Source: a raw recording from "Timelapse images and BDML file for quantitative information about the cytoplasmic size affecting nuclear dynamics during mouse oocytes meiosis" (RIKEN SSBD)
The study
The authors followed live mouse oocytes with normal, experimentally halved or experimentally doubled cytoplasm through meiosis I by 3D confocal time-lapse, to test whether and how cytoplasm size matters for the acentrosomal spindle and chromosome alignment.

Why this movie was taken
It is one of several recordings of oocytes listed as having doubled cytoplasm, to be compared with other cytoplasm sizes. Magenta: chromosomes (H2B-mCherry). Green: microtubule-organising centres, MTOCs (mNeonGreen-Cep192). Label names are inferred from companion recordings. Single panel, 53 µm field around the chromosomes, smaller than the cell; 400 by 400 pixels, 0.133 µm per pixel. There are 82 frames; the interval is not recorded (3 or 5 min in other recordings, so roughly 4 or 6.75 h in total, inferred). Time of nuclear envelope breakdown is not recorded. Each frame is a maximum projection of 28 planes 1 µm apart, lightly smoothed, with fixed contrast per channel, so depth is lost. The spindle is unlabelled and may be side-on, tilted or end-on. The stacks were apparently top-hat filtered and registered, so cytoplasm and overall drift are not shown. Sudden dimming may be loss of focus.

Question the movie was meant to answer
In an oocyte with doubled cytoplasm, how do the MTOCs and chromosomes change in number, shape and arrangement during meiosis I, and when?

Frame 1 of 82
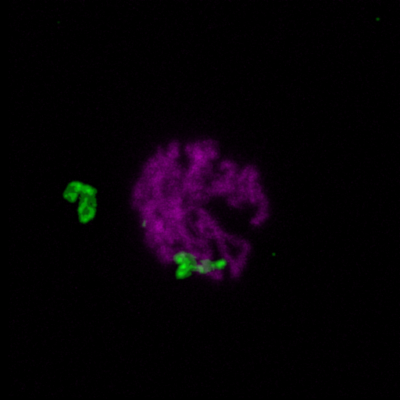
The oocyte appears to be at the very start of meiosis I, around nuclear envelope breakdown, with no spindle arrangement yet. Its H2B-marked chromosomes are loosely condensed, merging strands that still fill a rounded territory about 18 µm across, the form of a nucleus. A chromosome-poor gap within it is probably where the nucleolus sits or sat. The envelope is unlabelled, so whether it is intact cannot be told.

Mouse oocytes lack centrioles. Instead, MTOCs, Cep192-containing assemblies of pericentriolar material, nucleate microtubules along with the chromosomes. In other work, a few large MTOCs loosen and stretch along the nucleus, fragment, and are sorted by motors such as kinesin-5 into two poles, while bivalents gather in a belt and then align on a metaphase plate. Here Cep192 is concentrated in two large, irregular bodies: one drawn out along the chromosome territory's edge, consistent with that stretching, and a bent one about 5 µm away, apparently in the cytoplasm. A few tiny specks are also present.

Doubling the cytoplasm may add MTOC material and spindle components, but also dilute factors from the single nucleus. The experiment asks whether such an oocyte can still fragment and sort its MTOCs into two poles and align its chromosomes.

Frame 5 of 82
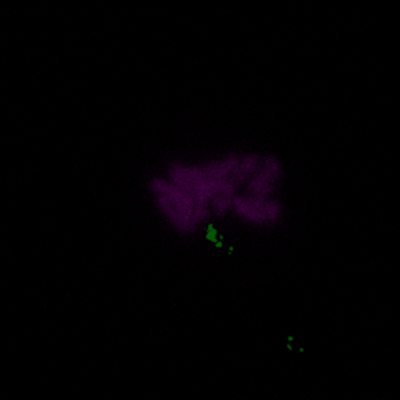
The nucleus has most likely broken down and the chromosomes are drawing together. The H2B-marked territory loses its round outline, the gap attributed to the nucleolus closes by frames 3–4, and the mass flattens from about 18 µm to 10–11 µm in one direction while staying about as wide. With no envelope holding them apart, condensing chromosomes can be gathered by early microtubules or actin, both unlabelled here.

The MTOC beside the chromosomes now lies just outside the mass, next to a notch. It stays coherent through frame 4, then appears as a small body with separate granules, as expected if its pericentriolar material is fragmenting under kinase regulation and microtubule forces. However, both labels dim steadily, so material leaving focus could exaggerate this loss.

The cytoplasmic MTOC is gone after frame 3. A different-looking ring-shaped cluster appears at frame 4 far away on another side of the chromosomes, then dwindles to three specks. It is probably another MTOC entering view rather than the same one relocating. No poles are evident.

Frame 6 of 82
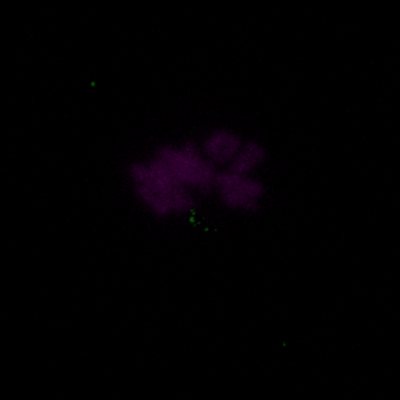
The chromosomes are probably condensing further and resolving into separate groups, while the MTOC beside them looks more fragmented but has not spread. On one side of the H2B mass, a rounded lump about 4–5 µm across and a smaller neighbour now stand apart, and the notch facing the MTOC is wider. Mouse oocytes have 20 bivalents, so each lump probably holds one or a few. Blur alone would tend to merge them, though dimming can exaggerate gaps. The territory stays about 18 µm wide, with no belt or plate.

The compact Cep192 body is replaced by about seven or eight small granules, but they occupy the same few micrometres. Fragmentation would fit, yet both labels have dimmed again, so these could be just the brightest cores of a body leaving focus. The distant cluster is down to one speck, and a new speck lies about 12 µm beyond the chromosomes on the opposite side, probably a minor cytoplasmic MTOC. Two isolated specks do not make poles.

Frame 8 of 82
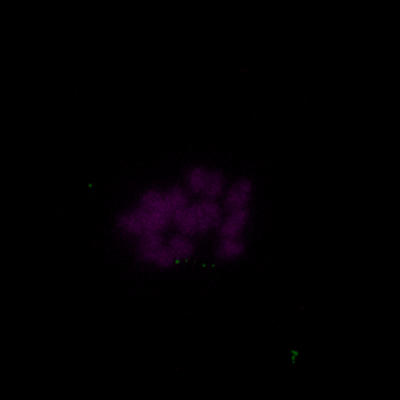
The chromosomes keep separating into distinct bodies, but the oocyte still has no spindle axis. The H2B mass stays about 18 µm wide and has opened slightly in the other direction, to roughly 13 µm, as gaps appear between its lumps. On one flank, three lumps form a row about 10 µm long, probably a few condensed bivalents. Early microtubules may be pushing chromosomes apart, though condensation and turning of the mass could look similar.

The nearby MTOC now shows as five granules strung about 5 µm across the mouth of the notch, level with the chromosome edge. That suggests modest spreading along the chromosomes, but only one granule was detectable a frame earlier, so the count reflects visibility as well as fragmentation.

The distant cluster recovers from one speck to three and then a hooked body about 2 µm long, so its earlier dwindling was probably mostly lost visibility. It lies about 15 µm from the chromosomes, perhaps slightly nearer. The speck on the opposite side vanishes, then one appears at about 6 µm; whether it is the same MTOC is unclear.

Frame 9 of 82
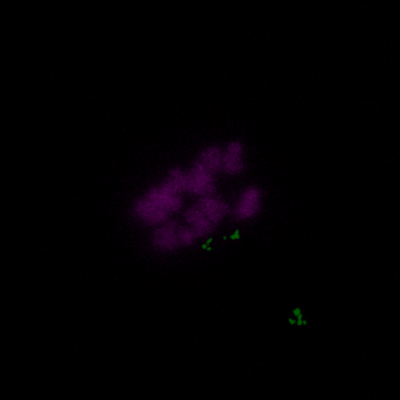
The chromosomes and their nearby MTOC appear to be turning as a unit while the chromosome mass loosens further. The long side of the H2B mass tilts, and the line of Cep192 granules along its edge tilts the same way by about 25°. The distant cluster keeps its bearing, which argues against rotation of the whole oocyte. Microtubules probably couple this MTOC to the chromosomes, although rearranging bivalents could mimic a turn.

The three-lump row from frame 8 has opened: a body about 4.5 µm long, probably one or two bivalents, now stands alone beside a gap of 2–3 µm. The near MTOC still spans 5 µm but shows two groups about 4 µm apart, one of several granules and one compact, with a speck between. Motor-driven clustering is possible, but both labels are brighter, so better visibility may suffice.

The distant cluster, now about five granules, lies some 2–3 µm nearer the chromosome centre, perhaps being drawn inward. The opposite speck is gone, and no bipolar axis exists.

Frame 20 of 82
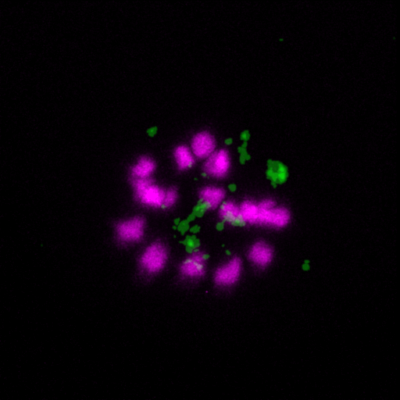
The chromosomes have separated into individual bodies and spread into a ring about 22 µm across, with the nearby MTOC moving inside it. That arrangement suggests early prometaphase, with microtubules growing from the central MTOCs and chromosomes and pushing bivalents outward. About 15 bodies are distinguishable; 20 bivalents are expected, so some overlap. The ring is clearest by frame 15, around one chromosome. By frame 20 a row of chromosomes reaches inward. It could be a tilted belt or the surface of a microtubule ball.

Cep192 lengthens along the chromosome edge by frame 11, then spreads inward as a branched chain with scattered granules, consistent with fragmentation. Returning brightness inflates the count, but not the relocation.

The distant MTOC is now one compact 3–4 µm body, so its earlier granules were probably bright cores of this body rather than true fragments. It swings around the chromosomes, staying 16–20 µm from their centre until frame 17, then closes to about 11 µm by frame 20, while the chromosomes turn about 20° in the same sense. It was probably captured by microtubules and drawn in by dynein. Several minor cytoplasmic MTOCs also surround the array; one moves from about 17 to 10 µm from the chromosome centre between frames 14 and 19, so the cytoplasm supplies more than one MTOC. No two poles exist yet.

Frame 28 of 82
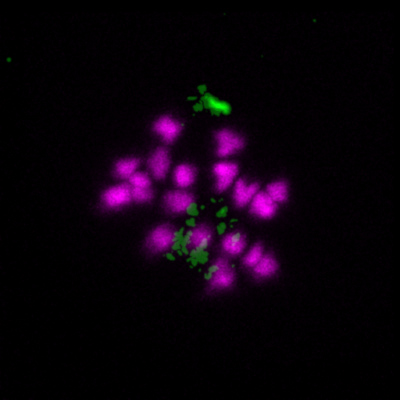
The oocyte's MTOC material is sorting into two unequal groups with most chromosomes between them, a first hint of a bipolar axis. The compact MTOC swings about 55° around the chromosomes, which turn much less as a whole. It comes to about 10 µm from their centre by frame 23, the end of its approach, and lies about 13 µm away by frame 28, just outside them. Nearby granules gather beside it by frames 25–28, while it changes from a rounded body to a bright bar about 4 µm long.

The fragmented Cep192 chains draw out in frames 24–27, then become scattered granules concentrated among the chromosomes at the opposite end. The groups' separation grows from about 13 to 19 µm. Kinesin-5 sliding and dynein-driven clustering would explain this, although tilting of the array could contribute.

The chromosome ring breaks up by frame 28, leaving about 19 distinguishable bodies, some two-lobed as expected of bivalents. They remain scattered over 24–25 µm, without a plate, so MTOC sorting appears ahead of alignment.

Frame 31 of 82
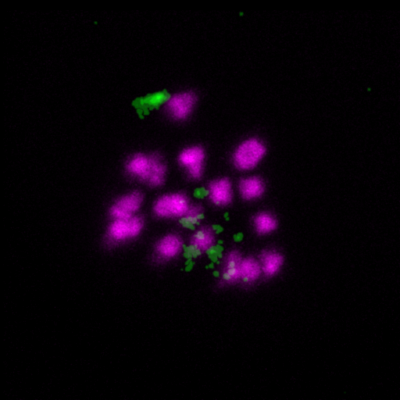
The forming spindle now behaves more like one connected structure, but one pole is much better organised than the other. The compact MTOC swings about 25–30° around the chromosomes. This time many chromosomes turn in the same direction, unlike its earlier independent swing, so microtubules probably link the two more firmly. The granules beside this MTOC merge into it by frames 29–30, as expected of dynein-driven clustering.

One chromosome leaves its neighbour between frames 30 and 31 and ends up against the compact MTOC, 3–4 µm from its centre and well apart from the others. It was probably captured at a kinetochore and pulled poleward, as happens in prometaphase before stable biorientation, although turning of the array in depth could exaggerate the movement.

At the other end, Cep192 granules stay scattered over about 10 µm among the chromosomes and do not gather into a pole. The MTOC groups remain about 19–20 µm apart, so elongation has largely paused, and no plate has formed.

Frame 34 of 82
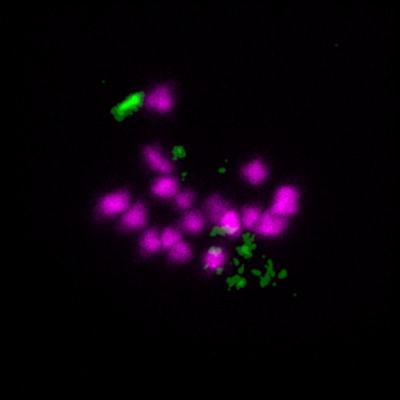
The spindle is becoming more clearly bipolar, as the scattered MTOCs leave the chromosomes and form a second, still unfocused pole region. Most Cep192 granules now lie beyond the chromosomes, opposite the compact MTOC. The two groups separate steadily, from about 20 to 26 µm, so the pause in elongation was brief. Kinesin-5 sliding of antiparallel microtubules probably drives this. Tilting could add apparent length, but would less easily explain why one granule cluster, probably the same one throughout, moves the other way, from about 13–14 to 9 µm from the compact MTOC. That fits continued sorting toward opposite poles.

The row of chromosomes formerly among the scattered granules shifts back toward the others, leaving a loose, curved band between the MTOC groups. This may be early congression, but the bivalents still spread about 15 µm along the axis. The chromosome captured at the compact MTOC travels with it, still about 4 µm away and unaligned.

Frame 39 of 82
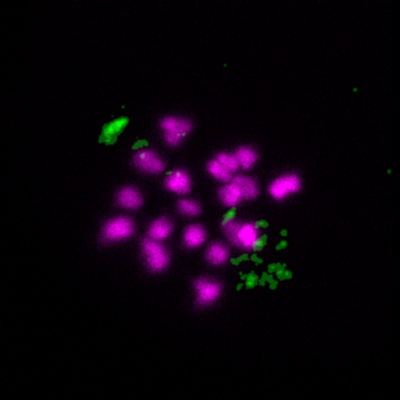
The spindle has stopped lengthening but keeps sorting MTOCs, and most chromosomes are no closer to aligning. The MTOC groups stay about 27 µm apart while their axis turns roughly 10°, with chromosomes on both flanks shifting in the same sense, as expected of a coupled array. The lone granule cluster closes from 9 to about 4 µm from the compact MTOC, mostly by frame 36, then stalls without merging. Dynein-driven transport is likely. The opposite pole's granules remain loose over about 9 µm, so the poles are still unequal.

The chromosome captured at the compact MTOC moves from about 4 to 8 µm away, partly toward the spindle middle. Plus-end-directed kinesins or attachment to the other pole could carry it. Between frames 37 and 38, however, another separates by roughly 5 µm and ends up level with the diffuse pole. The bivalents still span about 17 µm along the axis, so the loose band at frame 34 was not sustained congression.

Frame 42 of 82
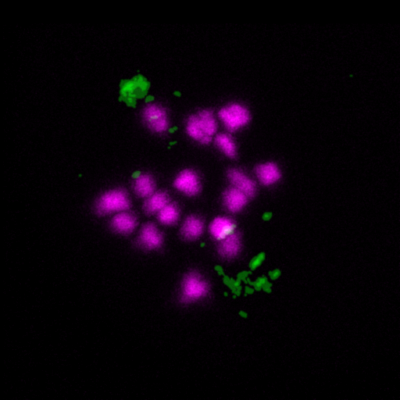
The spindle is elongating slightly again and has begun to turn back the other way, but its chromosomes are becoming more scattered. The main MTOC groups separate from about 27 to 29 µm, while their axis swings back roughly 15°, undoing the earlier turn. Chromosomes near the compact MTOC move with it, whereas those on the flanks turn little, suggesting looser coupling across the array.

One chromosome closes from about 6 to 4.5 µm of the compact MTOC, while another sits level with the diffuse pole, so the bivalents now span about 22 µm along the axis. Unbalanced kinetochore pulling would explain this, with biorientation still incomplete.

The satellite cluster beside the compact MTOC breaks into small granules rather than clearly merging. One granule, if it is the same throughout, moves away to a chromosome about 11 µm from that pole, as sorting toward the opposite pole could produce. The compact body looks rounder and more granular at frame 42, from loosening or a changed viewing angle. The diffuse pole remains about 8 µm wide, with a few granules still among chromosomes.

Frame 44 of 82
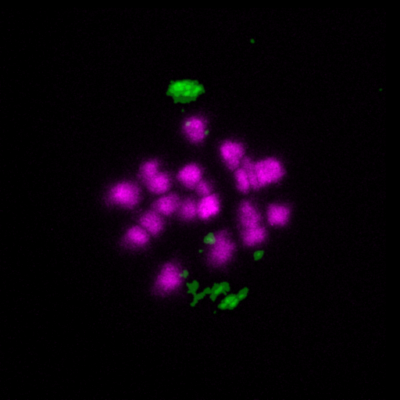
The spindle turns as a coupled unit while several chromosomes shift toward its middle, the first alignment-like movement since frame 34. Its axis swings steadily by about 20°, and this time chromosomes on both flanks and near both poles turn in the same sense, suggesting firmer microtubule coupling than in the previous interval. MTOC separation eases from about 29 to 27 µm, which tilt alone could explain.

A bright chromosome moves from about 8 to 12 µm from the diffuse pole, leaving behind the Cep192 granule that overlapped it; kinesin-driven congression or attachment to the other pole could carry it. Some chromosomes on one flank also move midward. The bivalents now span about 19 rather than 22 µm along the axis, but one chromosome still lies near each pole, so there is no plate.

The compact MTOC flattens into a cap about 5 µm wide across the axis, and the diffuse pole's granules form fewer, larger pieces over a similar width. Clustering is likely, though the changing view may contribute.

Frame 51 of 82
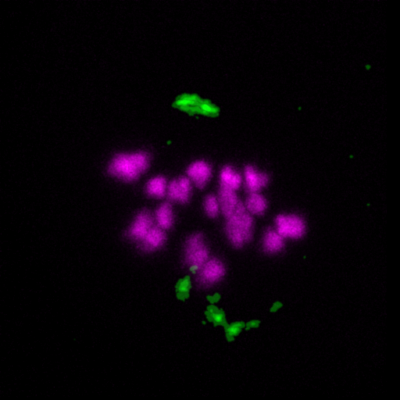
The chromosomes are now congressing: both polar outliers move inward and a broad prometaphase belt forms, though not yet a metaphase plate. The chromosome near the compact MTOC retreats from about 5 to 10 µm by frame 47, and the one beside the diffuse pole then rejoins the flank. Plus-end-directed kinesins and growing biorientation probably drive this. Pole separation merely fluctuates around 26–29 µm, so collapse does not explain it. The span of chromosome centres along the axis shrinks from about 20 to 11 µm by frame 49, then relaxes to 14 µm, with two chromosomes still lagging toward the diffuse pole. During that relaxation the belt and both poles turn together, so tilt may contribute.

The compact MTOC becomes a thin bar about 6 µm wide, then shows two parallel strands, probably a disc or ring capping a broad pole, seen nearly edge-on. Most Cep192 granules among the chromosomes clear toward the opposite pole, but form a loose arc about 12 µm wide, so sorting has outpaced focusing.

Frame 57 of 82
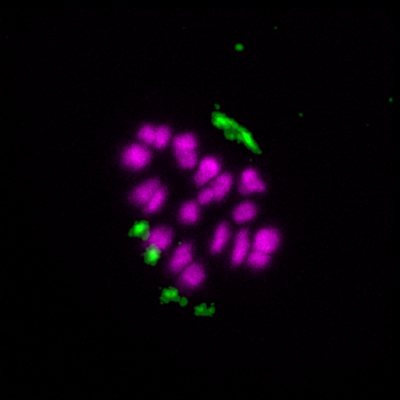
The spindle appears to shorten and turn as one unit, and although more bivalents look bioriented, they still do not form a plate. Pole separation falls from about 27 to 22 µm by frame 54, then fluctuates around 21–23 µm. As the poles close in, the chromosome centres first spread from about 15 to 19 µm along the axis, and two Cep192 clusters of the diffuse pole come to overlap chromosomes at frames 53–55; by frame 56 the span is back to about 14 µm and the clusters are clear. A broad belt tipping in depth would shorten the axis and thicken the belt together, so tilt probably explains much of this. Reduced outward sliding against inward motor forces could add to it, because the compact MTOC stays narrow rather than opening face-on.

The MTOC axis turns about 30° and many chromosomes turn with it, so coupling remains strong. One dense mass resolves into two side-by-side bivalents by frame 53. These and several others become elongated roughly pole to pole, as expected if their kinetochores are pulled from opposite sides. Yet chromosome centres still span about 14–15 µm at frames 56–57, with a small group level with the diffuse pole's granules.

The compact MTOC lengthens from about 6 to 8 µm across its pole. Opposite it, Cep192 gathers into about four larger clusters, but these remain spread over 13–14 µm, so clustering has not focused that pole.

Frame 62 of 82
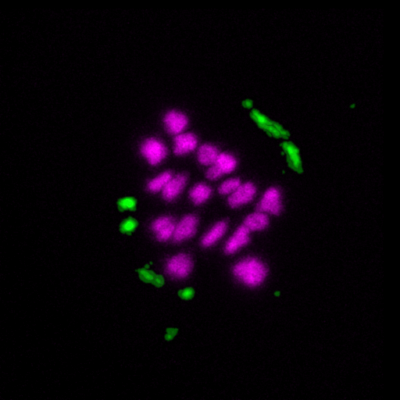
The spindle stays bipolar and keeps turning as one coupled array, but its poles are becoming broader rather than focusing, and alignment remains incomplete. The MTOC axis turns about 20–25°, mostly after frame 59, and the elongated bivalents turn with it, staying roughly pole to pole, as stable biorientation would produce. Seven or eight chromosomes form a row facing the formerly compact MTOC, possibly one side of a tilted ring or belt. Chromosome centres still span about 15 µm along the axis, so there is no plate.

That MTOC opens into a loop at frame 59, supporting a broad ring or disc, then widens from 8 to about 11 µm and shows a break at frame 62. Outward forces or loosening could stretch it, though tilt may contribute. A Cep192 granule about 9 µm away reaches its end by frame 60, probably drawn in by dynein. Opposite, two clusters clear the chromosomes, but the pole remains about 14 µm wide. Pole separation fluctuates around 19–24 µm without sustained change.

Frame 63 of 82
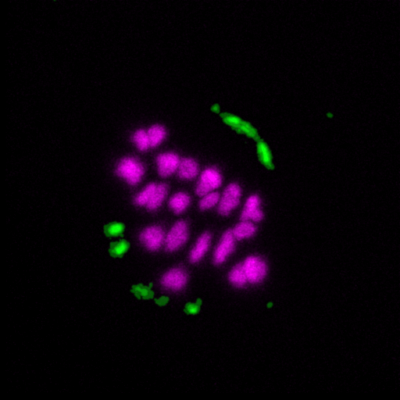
The spindle turns as one coupled array without aligning its chromosomes, and it has reversed direction. Its MTOC axis swings back by 10° or so, and the elongated bivalents tilt the same way by a similar amount, so they stay nearly pole to pole, supporting biorientation. Pole separation holds near 23 µm, and chromosome centres still span about 14–15 µm along the axis, with one chromosome remaining near the diffuse pole.

Two lumps at the ends of the chromosome array become two-lobed. They are probably overlapping bivalents, or the paired homologues of single bivalents, newly visible as the array turns. About 20 bodies can now be distinguished, close to the expected number, with no sign of anaphase separation.

The broad Cep192 arc reconnects through a thin bridge and stays about 10 µm wide, so the break noted at frame 62 was not lasting fragmentation. At the opposite pole, one cluster splits in two, while the outermost piece disappears, perhaps joining its neighbour or leaving view; that pole stays unfocused.

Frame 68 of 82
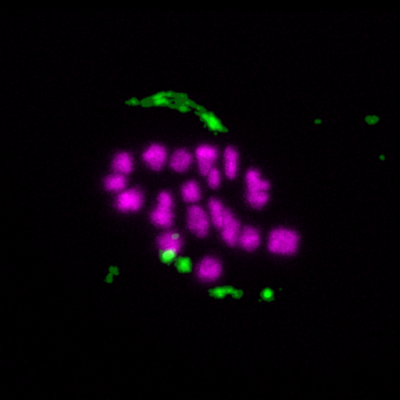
The spindle axis turns rapidly, yet the spindle still does not align its chromosomes. The axis between its MTOC groups swings by about 45°, mostly at frames 64–65 and 67–68, and elongated bivalents in its middle turn by a similar amount. The chromosomes' positions as a group turn only about 25°, so the bivalents have re-pointed toward the poles further than the array has moved bodily. Their continued pole-to-pole orientation supports biorientation, and microtubules probably transmit the rotation. Pole separation stays near 21–24 µm, while chromosome centres still span about 15–16 µm along the axis.

The broad Cep192 arc lengthens from about 11 to nearly 14 µm and shows parallel strands, so that pole is widening into a disc or ring rather than focusing. At the opposite pole, two compact clusters persist as a pair and come to overlap a chromosome in projection. They stay about 20 µm from the arc, so tilt or sideways movement is likelier than transport toward it.

The two-lobed lumps at the array's ends separate. They were probably neighbouring bivalents, not paired homologues, because one pair moves apart mainly across the axis, unlike anaphase.

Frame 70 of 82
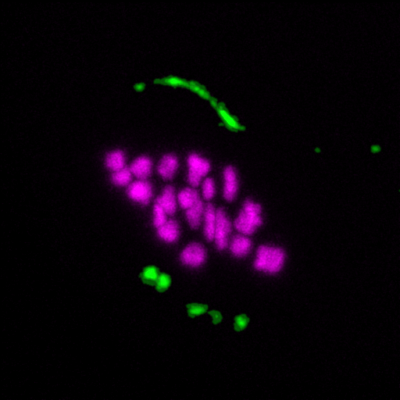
The chromosomes now form a tighter, oblique belt between two broad poles, the most metaphase-like arrangement since frame 49, but still not a plate. Their centres span about 12–13 µm pole to pole, down from about 15–16 µm, and the chromosome nearest the diffuse pole comes to lie about 7 rather than 4 µm from its closest Cep192 cluster. The paired clusters that overlapped a chromosome also clear the array.

Continued congression could explain this, but the MTOC groups separate at the same time, from about 23 to 27 µm, and the arc thins to a nearly single strand, as if its disc were now edge-on. The spindle has therefore probably rolled more side-on, making tilt a substantial part of the change. It also turns by 10–15°, mostly at frames 69–70, and the elongated bivalents follow, still bioriented in appearance.

Neither pole focuses: both remain about 13–14 µm wide, one granule separates from the arc's end, and the opposite bar divides. No homologue separation is evident.

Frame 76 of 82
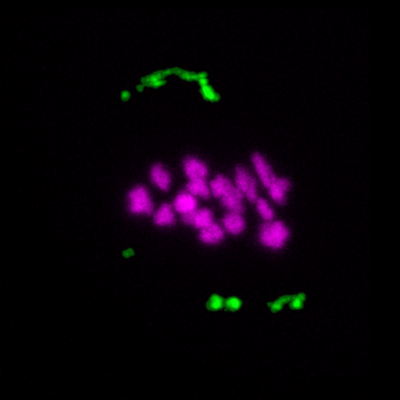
The spindle elongates to its longest so far and completes more of its MTOC sorting, leaving the chromosomes in a belt midway between two broad poles. Pole separation rises from about 27 to 31 µm, probably through kinesin-5 sliding, though further rolling side-on could add apparent length. The paired Cep192 clusters touch a chromosome again at frame 71, so their clearance at frame 70 was brief. They then move away until the nearest chromosome is about 9 µm off, level with the other clusters. Those others gather into one group by frame 72, then stretch out again, leaving this pole about 13 µm wide. The opposite arc kinks but does not focus.

The MTOC axis and elongated bivalents turn together by about 20°, supporting continued biorientation. The belt remains oblique and chromosome centres still span about 12 µm pole to pole, so elongation has not brought a plate, and no homologue separation is evident. A Cep192 granule newly visible beside the spindle probably came from the cytoplasm.

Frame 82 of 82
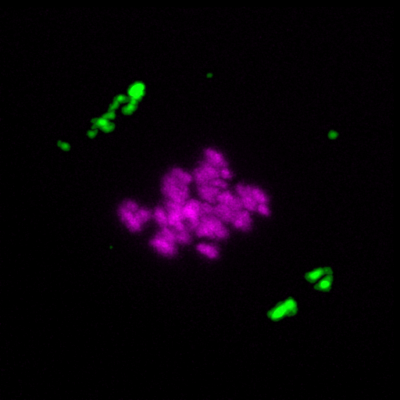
The chromosomes first tighten into the oocyte's closest approach to a metaphase plate, then most likely begin anaphase I. The H2B mass thins along the axis from about 13–14 µm at frames 76–77 to 9 µm at frame 78, then stays 8–9 µm thick through frame 81, nearly square to the axis and with bivalents packed side by side, so congression and biorientation are probably nearly complete.

At frame 82 the H2B mass abruptly widens to about 12 µm along the axis and breaks into smaller, dimmer lobes toward both poles. Its total signal hardly changes, so the chromatin has spread rather than left focus, and pole separation does not shorten, so tilt is an unlikely cause. Separase cleaving arm cohesin and releasing homologues would fit. Other doubled oocytes loosen and dim in the same way, in one case just before two chromosome groups move apart. Here one frame cannot confirm segregation, and central chromosomes still overlap.

Pole separation grows from about 31 to 33 µm before the splitting and to between 34 and 35 µm as it occurs, so elongation continues into it, while the axis turns about 25–30°. The diffuse pole narrows to about 10 µm, and the other concentrates Cep192 at one end. MTOC sorting and alignment were therefore achieved despite poles that never focused to points.

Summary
Without centrioles, this oocyte builds its spindle by fragmenting and sorting Cep192-containing MTOCs while microtubules, unlabelled here, move the bivalents. The frame interval is unrecorded; inferred times assume 3 or 5 min. At frame 1, large MTOCs lie beside and away from a nucleus-like chromosome territory, which compacts by frame 5, probably after envelope breakdown. By frame 20 (about 1 or 1.6 h), individual chromosomes form a ring around scattered Cep192 granules. A compact MTOC approaches and helps define one pole, while the granules sort toward the other; bipolarity is clear by frame 34 (1.7 or 2.8 h). Kinesin-5 sliding and dynein-driven clustering probably drive this.

Alignment is slower. Polar chromosomes are still present at frame 42 and congress by frame 51, and many bivalents point pole to pole by frames 57–62. The spindle turns back and forth, reaches about 31 µm by frame 76, and holds a compact, plate-like belt at frames 78–81 (about 4 or 6.5 h). Anaphase I most likely begins at frame 82.

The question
The movie answers this partly. Two large MTOCs give way to branched chains and granules (frames 1–20), joined by minor cytoplasmic MTOCs; the material sorts into unequal groups (28–34). The compact group becomes a bar, then a broad arc (51–68); the diffuse group condenses into a few clusters (57–82). Neither focuses to a point. MTOC counts are unreliable because visibility varies and projection merges bodies.

The chromosomes go from merged strands to a ring (20), scattered bivalents (28–42), a broad belt (51–76) and a near-plate (78–81). Bipolarity therefore precedes the near-plate by about 45 frames, although the belt often looks thicker when the poles look closer, so tilt hides some alignment.

Doubled volume cannot be assigned as the cause. Three other doubled oocytes begin with more numerous Cep192 pieces around the nucleus, and one forms much more compact poles. In a sparsely sampled fusion control the poles were also bars or rings, mostly 6–8 µm across at the plate against about 13 µm here.

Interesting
1. *The poles have unequal histories.* A compact, initially distant MTOC dominates one pole, while the other gathers mainly from fragments among the chromosomes (20–42). Pole organisation may depend on MTOC origin, and this oocyte's start with only two large bodies looks unusual. Confidence is moderate, because identity was lost early. Photoconvertible Cep192, already used in normal oocytes (PMC4501430), tracked in 3D, would test this.

2. *The spindle swings repeatedly and reverses,* near frames 40, 62 and 69–70. Over frames 63–68 the MTOC axis and elongated bivalents turn about 45°, but the chromosome array as a whole only about 25°. Weak cortical anchoring in a large cell could allow this. Coupling is fairly certain, though not rigid; the cause is not, because the whole oocyte may have rotated. Labelling the cortex, adding cytoplasmic fiducials and perturbing actin would separate these.

3. *Bivalents look bioriented long before they form a plate,* and splitting follows within about four frames of the plate. Attachment may mature before positioning forces balance, or anaphase may not wait for a long-lived plate. Confidence is low to moderate, because tilt widens the belt and the movie ends at once. Kinetochore labels, cold-stable microtubule assays, Mad2 imaging and longer recordings of control oocytes would test this.

